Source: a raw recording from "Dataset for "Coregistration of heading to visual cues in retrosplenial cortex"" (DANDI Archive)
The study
The authors image calcium activity in posterior dysgranular retrosplenial cortex of awake, head-fixed mice inside a round, air-floated chamber with visual cues on its wall, to study how this cortex aligns the sense of heading with visual landmarks. The collection includes local excitatory neurons and incoming axons, with the chamber turned by a motor, the chamber moved by the mouse, or the mouse itself turned.

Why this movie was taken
It is one of many recordings, not chosen for what it shows. A motor turns wall and floor around female mouse SKKS090 (first rotation block, lit according to the protocol). Excitatory neurons express GCaMP6s (Slc17a7-Cre transgenic), brighter when calcium rises with firing. One two-photon fluorescence panel, 1.63 µm per pixel. The clip has 150 frames over 0-59.6 s, each averaging 4 raw frames (about 0.4 s apart; timed at 10 frames/s as in the paper, although the file states about 20). Heading starts at 77 degrees; full turns end at 18.2, 36.9 and 55.4 s. Cue positions were not recorded. It is a central crop from part of a longer recording, lightly smoothed, with fixed contrast. Sideways motion was corrected; focus shifts remain and bleaching is uncorrected. The view may be rotated or mirrored.

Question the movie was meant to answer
Does the fluorescence of individual cells vary as the chamber turns, and is any variation related to heading across turns?

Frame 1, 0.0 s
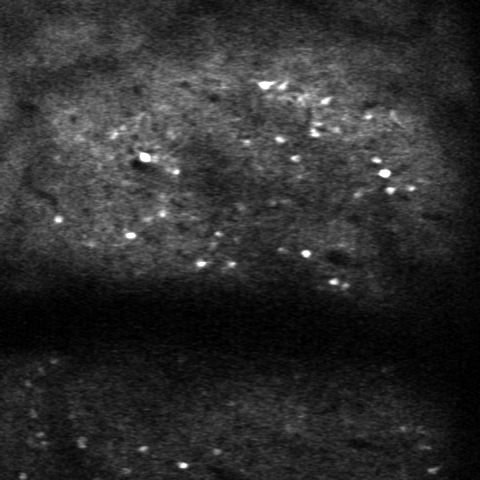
The excitatory neurons of posterior dysgranular retrosplenial cortex combine visual input with head-direction signals, and other work shows that some of them fire over a preferred range of headings. When such a cell fires, calcium enters through voltage-gated channels and GCaMP6s brightens within a few hundred milliseconds, then fades over a second or more. Here the motor turns wall and floor around a head-fixed mouse, so visual landmarks sweep past while the vestibular organs should sense little or no head rotation. At roughly 19 degrees per second, the slow indicator will smear and delay any tuning by tens of degrees.

At the start, a few dozen compact somata stand out from diffuse neuropil, the mesh of dendrites and axons that also carries GCaMP6s. Most other cell bodies barely rise above it, as expected if few neurons are strongly active at once. The brightest cells may be firing, but high indicator expression or a filled nucleus in an unhealthy cell would look the same in one frame. The broad dark band dividing the tissue is probably the shadow of a large surface vessel, perhaps the midline sinus; small dark gaps are probably vessels or unlabelled cells. Heading tuning would require the same cells to brighten at matching headings on successive turns.

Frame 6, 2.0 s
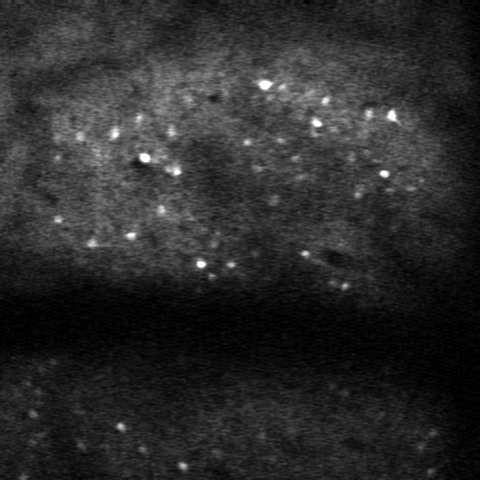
Calcium is falling in some excitatory neurons and beginning to rise in others as the chamber turns through roughly 40 degrees. Until 1.2 s, a cell in the upper middle of the main tissue area and a small group on its far side dim stepwise while their neighbours hold steady. That pace fits calcium clearance and slow GCaMP6s decay after firing that began before the clip. By 1.6 s, another cell near that group and two higher up have brightened, probably from new spiking.

The change at 2.0 s needs a different reading. Many somata on both sides of the dark band appear, fade or look rounder within one frame, and the fine neuropil texture softens. The tissue has probably shifted in depth, perhaps because the mouse moved, bringing different cells into the plane, so the brightening of the two upper cells is now ambiguous. The brightest cell beside a dark gap barely changes, which favours strong expression over a brief response. Heading tuning cannot yet be judged.

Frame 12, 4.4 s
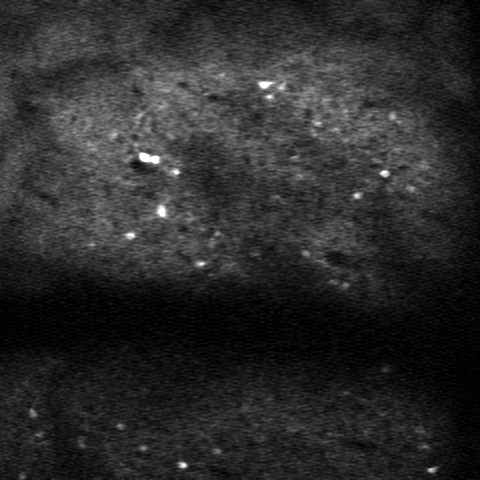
The tissue has settled back in depth by 2.4 s, and over the next two seconds, as the chamber turns through about 40 degrees, calcium falls in several excitatory neurons. The sharp neuropil texture returns and many somata seen at 2.0 s vanish together, which supports a brief focus shift rather than a burst of firing. The close neighbour of the brightest cell by the dark gap reappears in that same step, but it comes back clearly brighter than it was before the shift and stays so. Refocusing explains the step; added firing may explain the extra brightness.

With the plane steady, a pair in the upper part of the main tissue area dims stepwise from 2.4 to 4.4 s, as does a cell across the dark band. Neighbours hold steady, so this is probably calcium clearance with slow indicator decay after earlier firing. One cell below the bright pair, already rising at 1.6 s, is fully bright by 2.4 s and holds, which fits sustained spiking. The bright pair stays bright throughout, which fits strong expression or sustained activity. Only repeated turns can tie the transients to heading.

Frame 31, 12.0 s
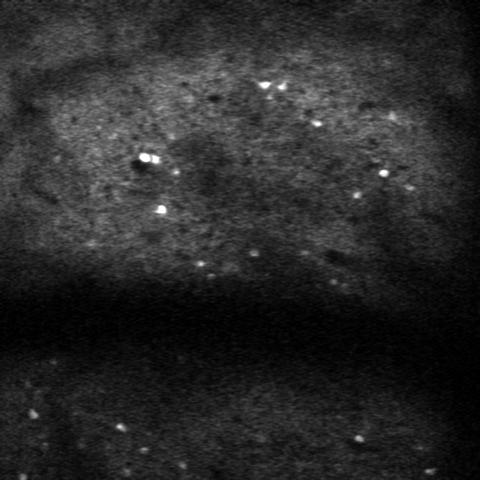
Excitatory neurons become active in a staggered sequence as the chamber turns through roughly 145 degrees, which is what a population with differing heading preferences could produce. A cell beside a small dark gap in the upper tissue brightens from 5.6 s, peaks around 8.0-9.6 s and is almost gone by 12.0 s. Two cells near the dark band's edge peak around 8.0 s, while another between the bright pair and that edge peaks at 9.6-10.8 s. Across the band, one cell fades as another switches on by 10.8 s.

Until 10.8 s the fine tissue texture is steady and neighbours in the upper cluster move in opposite directions, which favours individual firing over a common focus shift. At 11.2 s the texture shifts together on both sides of the dark band and stays displaced to 12.0 s, so the tissue has probably moved in depth and the last fades are less certain. The cell below the bright pair dims at 9.6 s and recovers by 10.8 s, before that shift, probably through renewed spiking. The pair's larger cell stays bright, while the smaller dips at 11.2 s.

Responses lasting several seconds probably combine sustained firing with slow GCaMP6s decay. With the first turn unfinished, movement or arousal could also explain them.

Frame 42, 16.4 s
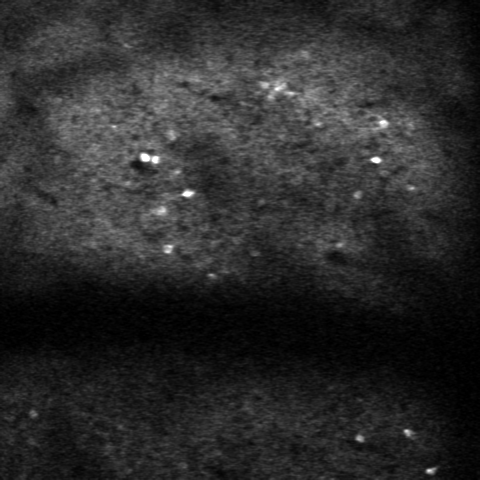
Activity passes from one set of excitatory neurons to another as the chamber turns through about another 85 degrees, extending the staggered sequence. The clearest handover is between close neighbours on the far side of the main area: one cell loses calcium over about 4 s from 13.2 s, while the cell beside it turns on within about a second at 14.4-14.8 s. Near the bright pair, a cell between it and the cell below switches on by 14.4 s. The cell below stays strong to 15.2 s and only then fades, so these two overlap rather than trade places. By 16.4 s the upper cluster has dimmed, and new cells have lit near the dark band and across it.

Onsets within about a second and slower fades fit GCaMP6s, and the larger dark gaps keep their outlines, so changing spiking is likely for the abrupt onsets. The fine neuropil texture, however, changes gradually on both sides of the dark band over these seconds. The tissue is therefore probably drifting slowly in depth, and slow fades could partly reflect cells leaving the plane. The cell below the pair, active on and off since 1.6 s, has covered most of a turn, too broad for sharp heading tuning. Repeats at matching headings are still needed, since the first turn ends at 18.2 s.

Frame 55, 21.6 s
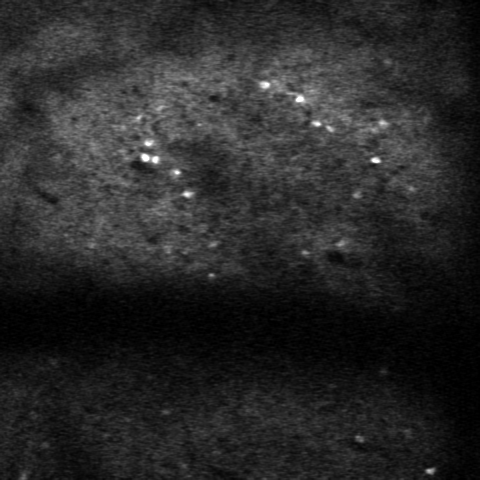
Calcium moves to a new set of excitatory neurons as the chamber completes its first turn at 18.2 s and passes back through headings already seen near the clip's start. A cell beside a far-side soma brightens briefly at 18.0 s. Two upper cells are up by 19.2 s, and by 20.0 s they form a bright row with two more, while the hazy cluster beside them fades. The cell just above the bright pair switches on by 20.0 s. Meanwhile, cells near and across the dark band dim over several seconds, as calcium clears or slow depth drift carries them out of the plane. Large gaps hold steady and the onsets are fast and staggered, so spiking is likelier than a focus shift for the row.

Two of the row's four cells also brightened in the first seconds at similar headings and dimmed by about 4 s, a first hint of heading-linked firing. It is a weak one. One of those two was also bright at 11.2-13.6 s, almost the opposite heading, another row member was bright continuously for the first 12 s, and the 2.0 s focus shift blurs the early comparison.

The bright pair's smaller member dims around 18.0-19.2 s and recovers by 20.8 s, through changing activity or small depth movements.

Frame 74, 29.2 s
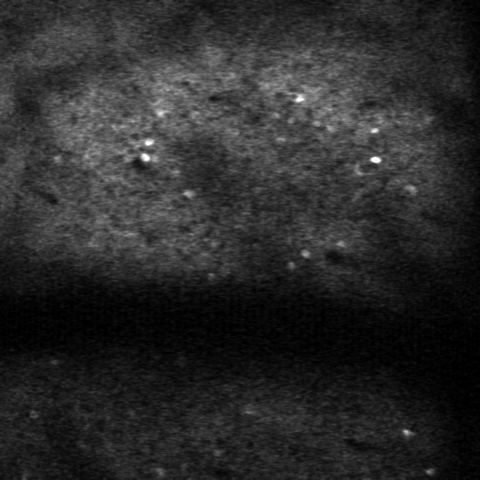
Calcium drains from the active excitatory neurons one after another and rises in a few others as the chamber turns through about 145 degrees, revisiting headings first seen at about 3-10.6 s. In the upper row, the topmost cell fades from 22.8 s and is nearly gone by 25.6 s; another holds on until about 26.8 s.

These fades do not repeat the first turn. The topmost cell stayed bright through these headings then, and the other had faded by about 4.4 s, so its response now lasts roughly 90 degrees longer. The smaller member of the bright pair drops by 22.8 s and stays low, although it was bright at these headings on the first turn. The cell above it is nearly gone by 23.2 s and returns at 28.8 s, so it was active twice within half a turn. Activity here follows heading loosely at best.

Across the band, one cell fades as its neighbour brightens, probably through changing spiking. From about 24 s the fine tissue texture also begins to waver every 2-3 s on both sides of the band, which points to repeated small depth movements. At 29.2 s a ring-like outline and rounder somata fit one of these, making the latest appearances less certain.

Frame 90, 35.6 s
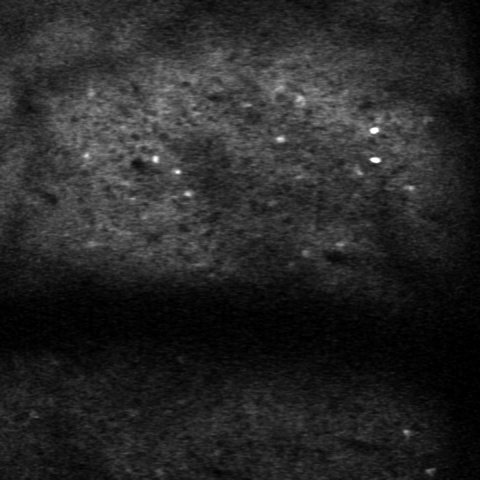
The brightest excitatory neuron, steady since the start beside the large upper gap, loses its signal as the chamber turns through roughly 125 degrees. It falls from 29.6 s and is near background by 33.6 s. A fade over about 4 s suits calcium clearance after long firing, although slow movement out of the plane could add to it. As it fades, its close neighbour by the gap rises faintly at 31.2 s and is bright by 33.6 s; a cell farther along follows by 34.4 s and strengthens by 35.6 s. The gap itself keeps its place, and neighbours changing in opposite directions favour changed spiking. The newly bright neighbour also flickers within a second, which fits the small depth movements under way.

The cell above the pair flickers between 29.6 and 32.0 s, then fades to near background by 34.4 s. On the first turn it was silent at these headings and lit only around 20.0 s, so it gives no support for heading locking. The cell below the pair that faded after 15.2 s does not return at all; a different cell, between it and the pair, is the one bright at 31.2-31.6 s. The first turn's sequence at these headings is therefore not repeated by the same neurons.

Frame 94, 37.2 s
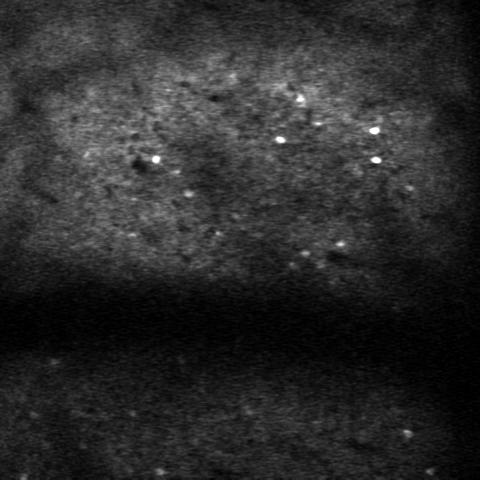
The chamber passes the end of its second turn at 36.9 s, and the clearest change follows at 37.2 s, when tissue movement is likelier than a shared burst of firing. Within one frame, somata sharpen or appear in the upper tissue, beside the large gap, near the dark band's edge and across it, while a small soma between the gap and the central tissue weakens and another higher up vanishes. Opposite changes over such distances fit a depth shift, as at 2.0 s, although some spiking could be mixed in.

The cell beside the gap illustrates this. It dims from 35.6 to 36.8 s, as if calcium were clearing, but regains full brightness in the single step at 37.2 s, so the dimming was probably defocus. A cell in the middle of the tissue softens by 36.4 s but is bright at 36.8 s, ahead of the wider change, so it is a better candidate for new spiking.

Two upper cells emerge at 37.2 s close to the heading where the upper row lit at about 19.2 s, but the shift makes this weak evidence for heading-locked firing.

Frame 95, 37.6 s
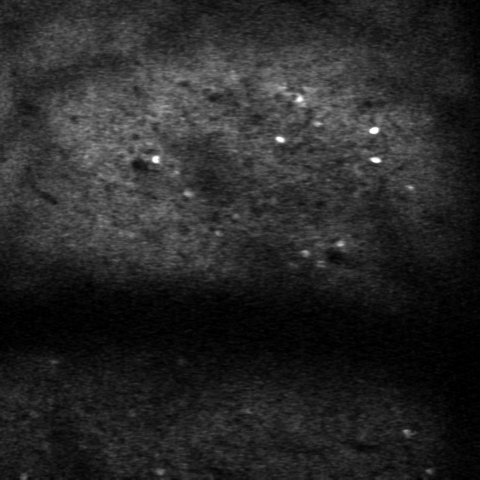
The tissue is probably still moving in depth, so the dimming of several excitatory neurons says little about their firing during the roughly 8 degrees turned since the last frame. Small somata fade together in the upper tissue, beside the brightest cell at a dark gap, lower in the main area and near the dark band's edge, and none clearly switches on. GCaMP6s usually takes longer than 0.4 s to lose that much signal. The non-fluorescent structures change too: dark gaps broaden or gain new outlines, a new gap appears in the upper tissue, and a short vessel-like profile becomes more distinct. Calcium cannot explain that, which supports the earlier reading of a shift at 37.2 s.

The brightest compact somata persist, as does the topmost bright cell. The smaller cell just below that one fades, so it is poor evidence for a heading response repeated from the first turn's end. The topmost cell remains a candidate, but needs a steady plane.

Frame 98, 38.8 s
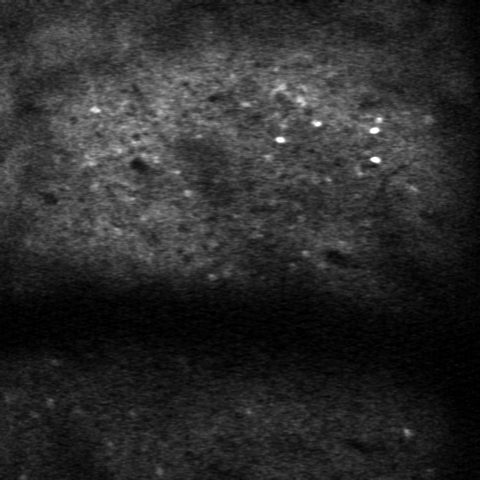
The tissue is probably still changing depth as the chamber turns about 23 degrees, so most cells that come and go here cannot be credited to spiking. The non-fluorescent anatomy moves with them: the slender vessel profile is cut as a rounder dark spot by 38.8 s, and a branching dark profile emerges on the far side. Somata beside the large gap near the dark band fade together.

The bright soma beside the upper dark gap dims stepwise and is almost lost by 38.8 s. Calcium clearance could contribute, but leaving the focal plane is at least as likely. Four other compact bright somata remain.

A soma just above one of these strengthens from 38.4 s, an upper cell brightens, and a new far-edge cell appears at 38.8 s. Some may be firing. The upper cell is the one of most interest, because the same cell lit around 2.0 and 20 s at similar headings. Depth movements have recurred every 2-3 s since about 24 s, at all headings, so they add scatter to such comparisons but are not tied to one view.

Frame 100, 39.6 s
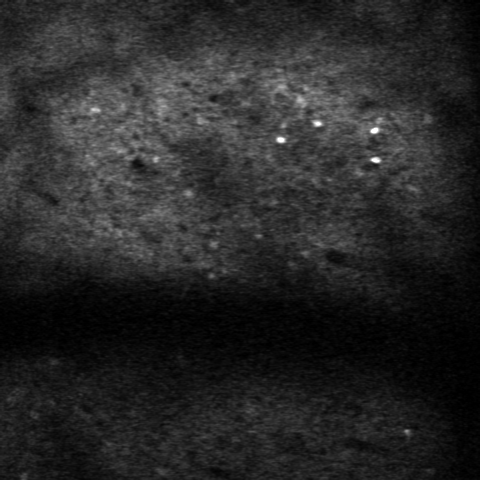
The tissue is probably still moving in depth, and partly reversing its earlier shift, so few of these excitatory neurons can be read for firing during the roughly 15 degrees turned. The vessel profile that was a round dark spot at 38.8 s becomes slender again by 39.6 s, and the branching dark profile on the far side fades. Calcium cannot reshape vessels.

Several somata across the dark band, the small one above a bright compact soma, and an upper cell dim or vanish over the same 0.8 s, and the neuropil texture softens. Some calcium may be clearing, but the shared timing favours defocus. The four brightest compact somata hold, so they tolerate a shift of this size and would be the safer cells to read for firing.

A cell beside the main upper gap brightens at 39.2 s and weakens by 39.6 s, faster than GCaMP6s usually decays. The soma that brightened above its neighbour at 38.4 s also fades, weakening its case for heading-linked firing.

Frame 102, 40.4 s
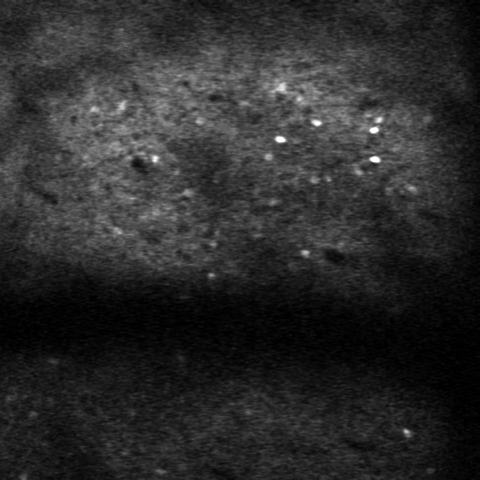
The tissue is probably moving back toward its earlier depth as the chamber turns about 15 degrees, so the wave of reappearing excitatory neurons is mostly refocusing, with some firing possibly mixed in. The soma beside the main upper gap is the clearest case: it all but vanishes at 40.0 s and is bright at 40.4 s, while the gap itself broadens and then regains its earlier outline. GCaMP6s would not normally lose and regain that much signal in 0.8 s, and calcium cannot reshape a gap.

Other somata sharpen together at 40.4 s, including one beside the gap near the dark band, one below a compact bright soma, an upper cluster and one across the band. The small soma above a bright one differs: it returns at 40.0 s, before that common step, and persists. Spiking is possible there, but it also faded with the defocus at 39.6 s, so its link to heading remains unproven. The four brightest somata hold.

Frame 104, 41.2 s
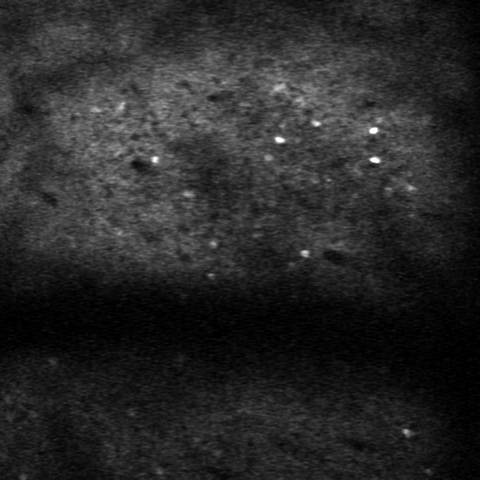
The tissue is probably slipping in depth again as the chamber turns about 15 degrees, so the fading of many excitatory neurons again cannot be taken as calcium clearance alone. Several faint somata in the middle of the main tissue area, and others higher up, weaken at 40.8 s and are nearly lost by 41.2 s. Over the same steps the slender vessel profile becomes shorter and thicker, and the gap near the dark band loses contrast; calcium would not explain either change.

The small soma above a compact bright one fades with this group, so its return at 40.0 s was probably refocusing too. The upper cluster also dims, close to the headings where upper cells faded near 4 s and 22.8 s, but defocus prevents a fair comparison.

A soma near the dark band's edge instead strengthens modestly at 40.8 s and holds, from either spiking or better focus. Three of the four brightest somata hold, while the upper middle one dims slightly.

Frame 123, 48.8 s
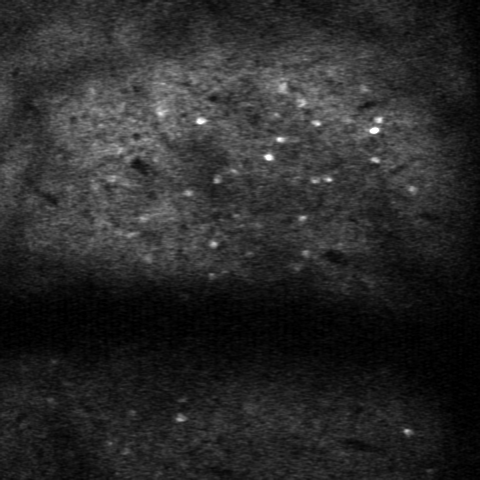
Firing probably changes in a few excitatory neurons while the tissue keeps moving in depth, as the chamber turns through roughly 147 degrees. The soma beside the main upper gap fades and returns every 2-3 s, in step with changes in the gap's shape and in tissue texture far from it, so repeated refocusing explains much of its flicker.

The best candidate for new spiking is a soma in the upper middle tissue, just below a bright neighbour. It is clearly up by 43.6 s, stays visible through the focus changes and is strongest at 48.8 s, when the neighbour dims. Another upper cell jumps between 46.4 and 47.6 s and stays bright, beyond its faint earlier reappearances. A cell across the dark band emerges at 48.8 s.

One of the four brightest somata weakens sharply by 48.8 s despite surviving earlier shifts, so its calcium may be changing. These headings recur from about 4-12 s and 23-30 s, but the soma in the upper middle and the upper cell were both dark on those passes. Their onset therefore does not repeat with heading, although slow drift may have kept them out of the plane earlier.

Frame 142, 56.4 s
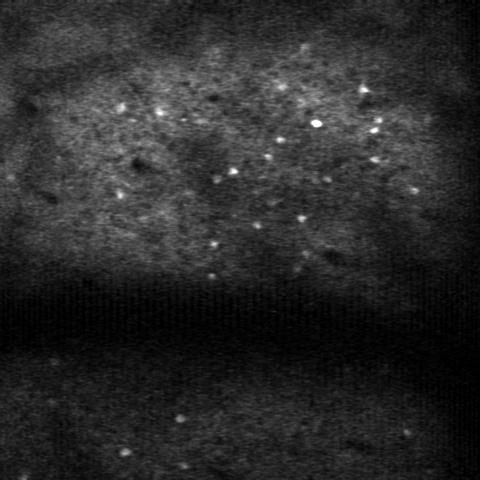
Firing passes through a series of individual excitatory neurons as the chamber turns about 147 degrees and completes its third turn at 55.4 s. The upper cell that lit at 47.6 s stays near its peak to about 51.6 s, then fades to less than half by 55.2 s, a pace that fits spiking followed by calcium clearance. An upper neighbour is bright only from 49.2 to about 51.6 s. Two others rise over several seconds: one in the middle, clear by 53.2 s, and one higher up from about 53.2 s that is very bright by 56.4 s. Cells rising and fading at different times favour activity, although depth movements every 2-3 s are mixed in.

Those movements make single-frame jumps unsafe. In the upper-middle pair the upper cell brightens in one step at 50.4 s, and the lower dips at 51.2-51.6 s but is back by 52.4 s. A soma beside the gap near the dark band flashes at 50.8 s, when the tissue texture also shifts.

The late upper cell is the best case for heading. The same cell brightened around 2.0, 20 and 39 s, close to this heading on each turn, and small depth movements affect it little. It was also bright near 12 and 47 s, however, at nearly opposite headings, so it is not sharply tuned.

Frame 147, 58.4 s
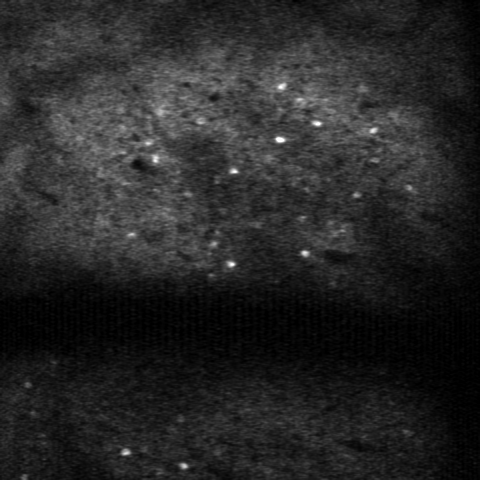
Two excitatory neurons switch on strongly as the chamber turns about 39 degrees, while the tissue shifts in depth. One across the dark band rises from 56.4 to a peak at 57.2 s, and one near the band's edge jumps between 56.8 and 57.6 s. From 56.8 to 57.6 s several upper and central somata fade while others appear beside the main upper gap, and the upper gap sharpens, so refocusing accounts for many of the swaps. The two bright newcomers are different: comparable shifts every 2-3 s over the previous 15 s or more brought neither to anything like this brightness, so new spiking is likely. The new plane then largely holds, although the soma beside the upper gap weakens by 58.4 s.

A compact upper-middle soma also strengthens stepwise to 57.6 s and stays bright, while its very bright neighbour dims. Slow opposite trends fit changing calcium, though focus could contribute.

The cell near the band's edge was bright at the clip's start, at headings not far from this, but stayed dark when they returned on the second and third turns. Its firing therefore does not follow heading on every turn. The depth movements occur at all headings, so they blur responses rather than imitate tuning.

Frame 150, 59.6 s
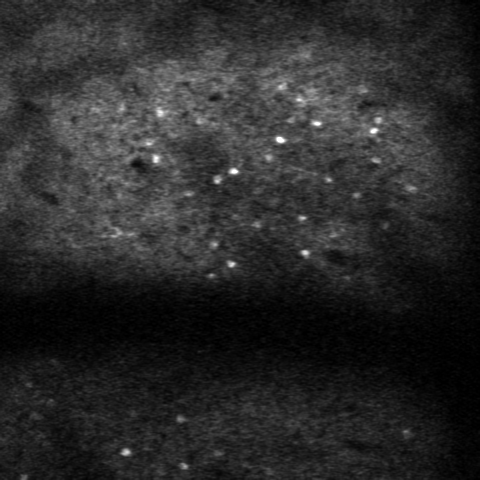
Few excitatory neurons clearly change firing as the chamber turns about 23 degrees, while the tissue keeps moving in depth. A soma just below the compact bright one in the middle of the tissue emerges at 58.8 s and strengthens stepwise to 59.6 s, while its neighbour stays bright. It was also visible before the last depth shift and returns as the tissue moves back, so refocusing explains part of this, and added spiking perhaps the rest.

Other changes look more like refocusing. The soma beside the main upper gap fades to 59.2 s and rebounds within one frame. A lower soma disappears as a fine branched process, probably neurite, enters the plane, and the slender vessel profile thickens.

The topmost bright soma, which lit only around 57 s, dims by 59.6 s. The upper cells that faded at these headings on earlier turns were different neurons, so this is not a repeated response. Individual cells do vary over these three-plus turns, but mostly in ways that change from turn to turn; heading tuning is not shown and would need motion-checked traces over more turns.

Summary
Excitatory retrosplenial neurons combine visual landmarks with head-direction signals, and GCaMP6s follows their firing with fast rises and slower fades. In this movie a changing minority of neurons, roughly 12-40 somata, was bright at any time. After a brief depth shift at 2.0 s, a steady plane to 10.8 s showed staggered activation. A second shift at 11.2 s and slow drift to about 18 s accompanied the loss of many early cells, while two far-side neighbours exchanged activity at 13.2-14.8 s. An upper row lit at 19.2-20.0 s and faded from 22.8 s. The brightest soma, by the large upper gap, went dark between 29.6 and 33.6 s as its neighbour rose. From about 24 s to the end the tissue moved in depth every 2-3 s, which explains much of the rapid flicker. Several cells still rose and fell over seconds, notably from 47.6 to 56.4 s, and two switched on strongly at 56.4-57.6 s. Visual drive, residual heading signals, arousal and movement could all have contributed.

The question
Individual cells do vary as the chamber turns. Some variation is probably real firing, because neighbours such as the far-side pair at 13.2-14.8 s change in opposite directions over seconds, which a common focus shift explains poorly.

The variation is not shown to follow heading. Across 134 somata, brightness profiles from the three full turns are unrelated on average (median correlation about 0). Only two somata exceed 0.5, where about one would by chance. Turnover dominates instead: 63, 41 and 50 somata were bright on turns 1, 2 and 3, but only 16 on all three, and a matching heading usually finds different cells. One upper cell did brighten near the same heading four times, around 2.0, 20, 39 and 56 s. It was also bright at nearly opposite headings around 12 and 47 s, and its overall repeatability is no better than chance. Weak or rare tuning cannot be excluded, since three turns, slow GCaMP6s and depth movement limit the test.

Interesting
1. From about 24 s the brain moved in depth every 2-3 s, on both sides of the dark band and at all headings. Breathing, licking or posture could drive it; the rotation itself is less likely. I am confident of the movement and unsure of its cause. Body tracking and a calcium-independent structural marker would test this.

2. The brightest soma beside the upper gap was steady for nearly 30 s, then faded within about 4 s and stayed dark, while its close neighbour remained. It may have stopped firing after a long active period, or drift may have removed it; fixed strong expression alone no longer fits. In other work, cell bodies about 10 µm across change little when displaced a few microns [PMC7318612], which favours a real change, but its neighbour here clearly flickers with depth. Confidence is low. Repeated volumetric imaging would separate these.

3. The active set was almost completely replaced within about 30 s while the surrounding tissue texture changed only modestly. Retrosplenial activity may wander between ensembles under constant rotation, or a small drift may be enough to swap the cells in view. Other tetrode work in mice classed only about 12% of retrosplenial cells as head-direction cells [PMC10932540], so weak heading repetition would not be surprising. I am sure of the turnover, not of its cause. Multi-plane imaging over many turns, in light and darkness, would test it.

